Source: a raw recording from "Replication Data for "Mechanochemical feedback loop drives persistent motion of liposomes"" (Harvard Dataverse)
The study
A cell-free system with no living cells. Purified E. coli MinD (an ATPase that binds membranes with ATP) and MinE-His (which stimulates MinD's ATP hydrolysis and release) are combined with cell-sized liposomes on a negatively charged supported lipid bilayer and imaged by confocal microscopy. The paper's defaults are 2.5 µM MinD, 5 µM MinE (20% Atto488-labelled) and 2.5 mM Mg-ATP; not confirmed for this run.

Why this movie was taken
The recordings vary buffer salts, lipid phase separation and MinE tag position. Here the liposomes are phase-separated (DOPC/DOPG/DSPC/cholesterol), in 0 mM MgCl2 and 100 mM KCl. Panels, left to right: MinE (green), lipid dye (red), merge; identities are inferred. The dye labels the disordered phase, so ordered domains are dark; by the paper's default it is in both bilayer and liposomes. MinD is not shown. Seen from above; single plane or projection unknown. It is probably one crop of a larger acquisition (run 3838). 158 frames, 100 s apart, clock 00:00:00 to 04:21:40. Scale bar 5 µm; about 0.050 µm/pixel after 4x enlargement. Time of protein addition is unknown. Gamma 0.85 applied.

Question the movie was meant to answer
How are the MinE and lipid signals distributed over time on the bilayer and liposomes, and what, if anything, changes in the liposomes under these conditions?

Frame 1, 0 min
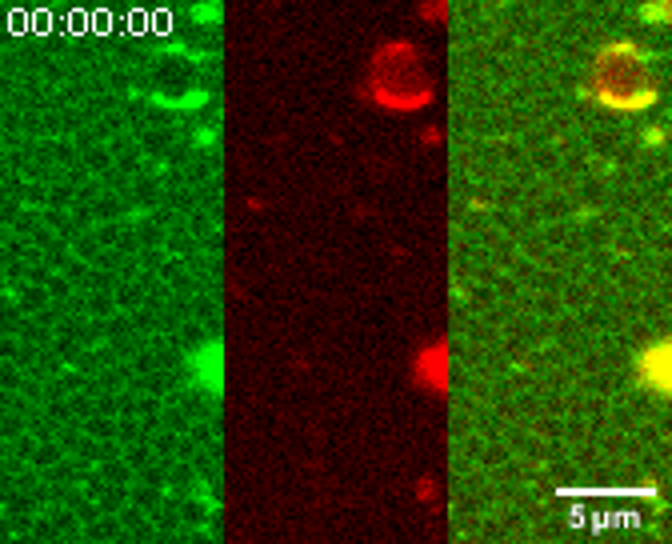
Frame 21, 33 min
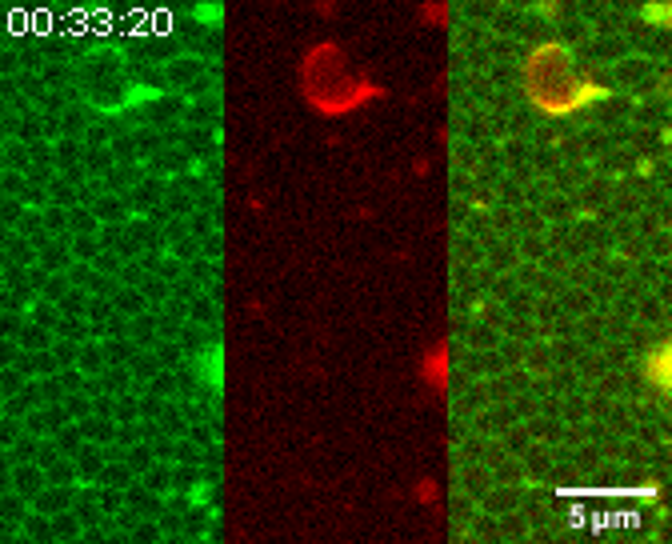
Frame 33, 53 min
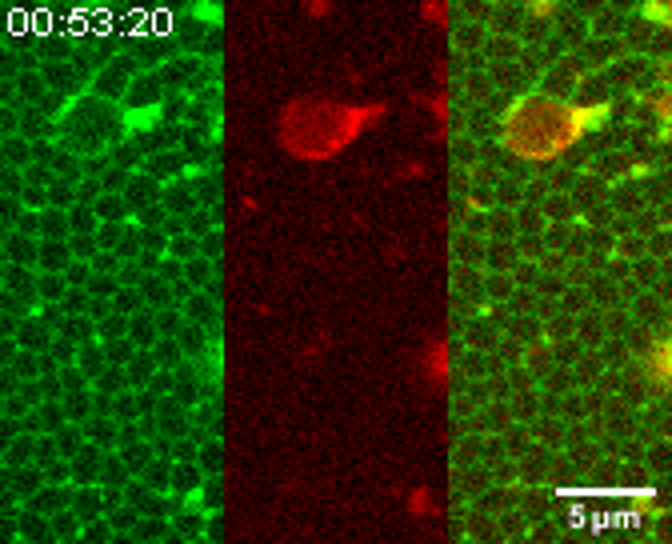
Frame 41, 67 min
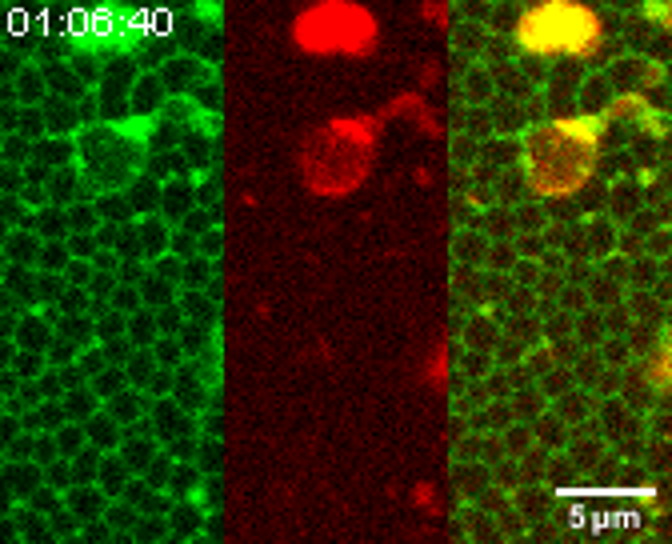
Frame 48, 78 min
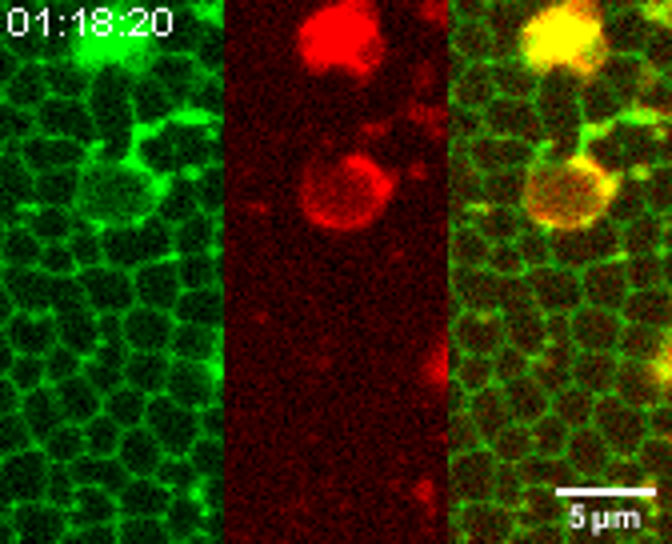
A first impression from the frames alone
A cell-sized liposome travels many body lengths in a sustained direction, then stalls, over a bilayer whose Min pattern stays in place. Seen: the liposome moves about 21 µm net. After leaving its bead it keeps one overall heading for more than an hour at about 0.1 to 0.2 µm/min, while bilayer spots, the bead and nearby aggregates hardly move. MinE is usually higher at its rear. Established: diffusion has no lasting heading, and stage drift would carry the fixed spots along. Inference: an asymmetric Min layer and asymmetric adhesion may sustain each other, so that a symmetric vesicle polarises and keeps moving without a travelling wave. The strong rear MinE during the stall shows that the bias alone does not set speed. Flow, with other vesicles held by adhesion, remains possible.

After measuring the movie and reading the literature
Liposome crawls persistently and leaves a Min-protein wake
A cell-sized lipid bubble on a protein-coated membrane really does crawl about 20 µm in a sustained direction, which is the main result its source paper announces in its title, and in most places it leaves protein lines running along its path; the cause of the motion was not tested here.

A liposome about 4-5 µm across crawls over a bilayer carrying a MinE network. Tracking confirms the first reader's main observation: 20.4 µm net in 262 min at 0.09-0.17 µm/min, MSD exponent 1.8, a mainly downward heading from 50 to 183 min and a real stall after about 200 min. Two fixed lipid spots drift only 0.2 µm. The first 17 min go up and left instead. Rendering and cropping cannot create this travel, but they probably favour movers.

The motion repeats in 4 of 5 other movies opened; all 6 liposomes tracked, this one included, are superdiffusive, exponents 1.57-1.97. In the fifth, a side view, the vesicle stays put. In the same run, the large liposome of crop 3838-1 goes up while the main one goes down, and its small neighbour heads 126° away from it. One common flow therefore does not explain the motion.

The decisive tests, without ATP or Min proteins, were not available, so cause is untested. MinE is richer at the rear edge in 4 of 4 measured liposomes, yet the bodies of most are nearly even. Polarity does not lead velocity, does not predict speed, and is strongest during the stall. Feedback is compatible with the data but these measurements do not favour polarity as the driver. All three vesicles followed to the end of run 3838 are slow by then, but network freezing precedes the main vesicle's stall by an hour.

The statement that the Min pattern stays in place needs correction. Beyond 4.8 µm it is fixed to within a tenth of a pixel in 10 min, but behind the vesicle it is remade. Lines lie along the path more than in control windows at 12 of 14 stations over four liposomes, but only 6 of 14 exceed every control, one vesicle shows in effect no wake, and stations on one track are not independent. I first thought these lines carried shed lipid. Matched for MinE brightness, the excess is small and partly baseline in the main movie and null in 3838-1, so I withdraw that.

The central finding is not new. The dataset record's title names it: a mechanochemical feedback loop drives persistent motion of liposomes. The nearest paper I could open, PMC12378535, cites that work for Min-driven continuous GUV motion; earlier Min work showed flat-vesicle spreading and tube growth. The source article was not reachable, so whether it describes the wake, the near-static network or the stall is unknown. What may be left is modest: a moving vesicle that often leaves an aligned track in a stationary protein network.

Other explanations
1. Stage drift or display artefact: excluded; fixed spots moved 0.2 µm against 20 µm. <1%.
2. Common fluid flow: against, differing headings, including two liposomes in one crop. Local flow is not excluded. 4%.
3. Passive diffusion: against, exponents 1.57-1.97 in 6 of 6 and the heading null. <1%.
4. Tether relaxation, recoil or spreading away from lipid clumps: the vesicle pulls away from a bright clump by a stretched neck (frames 21-52) and 3838-1 also starts at a clump. Against: motion continues more than 90 min after the neck is lost. Not tested without Min proteins. 10%.
5. Guidance by pre-existing network lines: against, measurable pre-passage orientation in the main movie is -0.41 to 0.02 at 5 stations. 5%.
6. Rear MinE is a consequence (lines converging, trail) rather than a driver: compatible with the lag and speed results. Concerns mechanism, not motion. About 40%.

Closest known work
Nearest opened: PMC12378535 (passages). Light-driven GUV migration on bilayers by adhesion asymmetry; it summarises Fu et al. 2023 as Min-driven continuous GUV motion. Same: adhesion-dependent motion on a bilayer, and the cited Min result. Differs: iLID/nano adhesion, no Min experiments.
Fu et al., Nat Phys 2023 (no PMC id; not opened; known by title and citation): same data and same claim.
PMC7986748 (opened, passages): Min oscillations stretch tubes and spread flat vesicles on a bilayer through adhesion, also without Mg and at 100 mM KCl, where spreading was slower. Differs: spreading, not whole-vesicle travel; no wake in the passages read.
PMC6823393 (opened; word search for motion, motility, movement, displacement found nothing): Min proteins made inside liposomes; abstract reports oscillatory deformation.
PMC11836640 (opened, passages): active-matter roadmap; no Min case seen.
PMC6956199 (abstract only): review of self-propelled cell-like compartments.
Left as possibly new: only the wake in the network; not found in what could be read.

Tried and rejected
Stage drift (36): rejected. Common flow (19): rejected as sole cause. Duplicate frames (1): none. Whole network moving with the liposome (28): rejected beyond 4.8 µm. MinE polarity as leading signal (19): not supported. Lipid shed into the wake (31, 37): an unmatched excess (7.1 vs 4.4; 7.2 vs 2.4) did not survive green-matching with block bootstrap in 3838-1 and is small and baseline-confounded in the main movie; claim dropped. Earlier fixed-axis wake test (28): post above pre at 5 of 5 stations, but off-track windows also rose at 3 of 5 (+0.23, -0.03, +0.31, +0.04, +0.01), so it was replaced by path-oriented windows with off-track controls (37). Automatic static-peak tracking near the aggregates gave shifts up to about 1.3 µm (11); those peaks are in or near the liposome's path or upper clumps and were not used as references. One 3838-7 track (C) was lost and discarded for D (15); the large 3838-1 track has 10 interpolated frames.
Rendering: authors' crops, 8-bit AVI, gamma 0.85, unknown plane or projection. These cannot create 20 µm of travel past fixed spots, but clipping and gamma distort intensity ratios, and a projection would merge vesicle and bilayer MinE, so rear/front ratios are not occupancies. Time averaging (3-5 frames) and smoothing affect the wake index and lags, not the displacement. Crop choice probably favours movers.

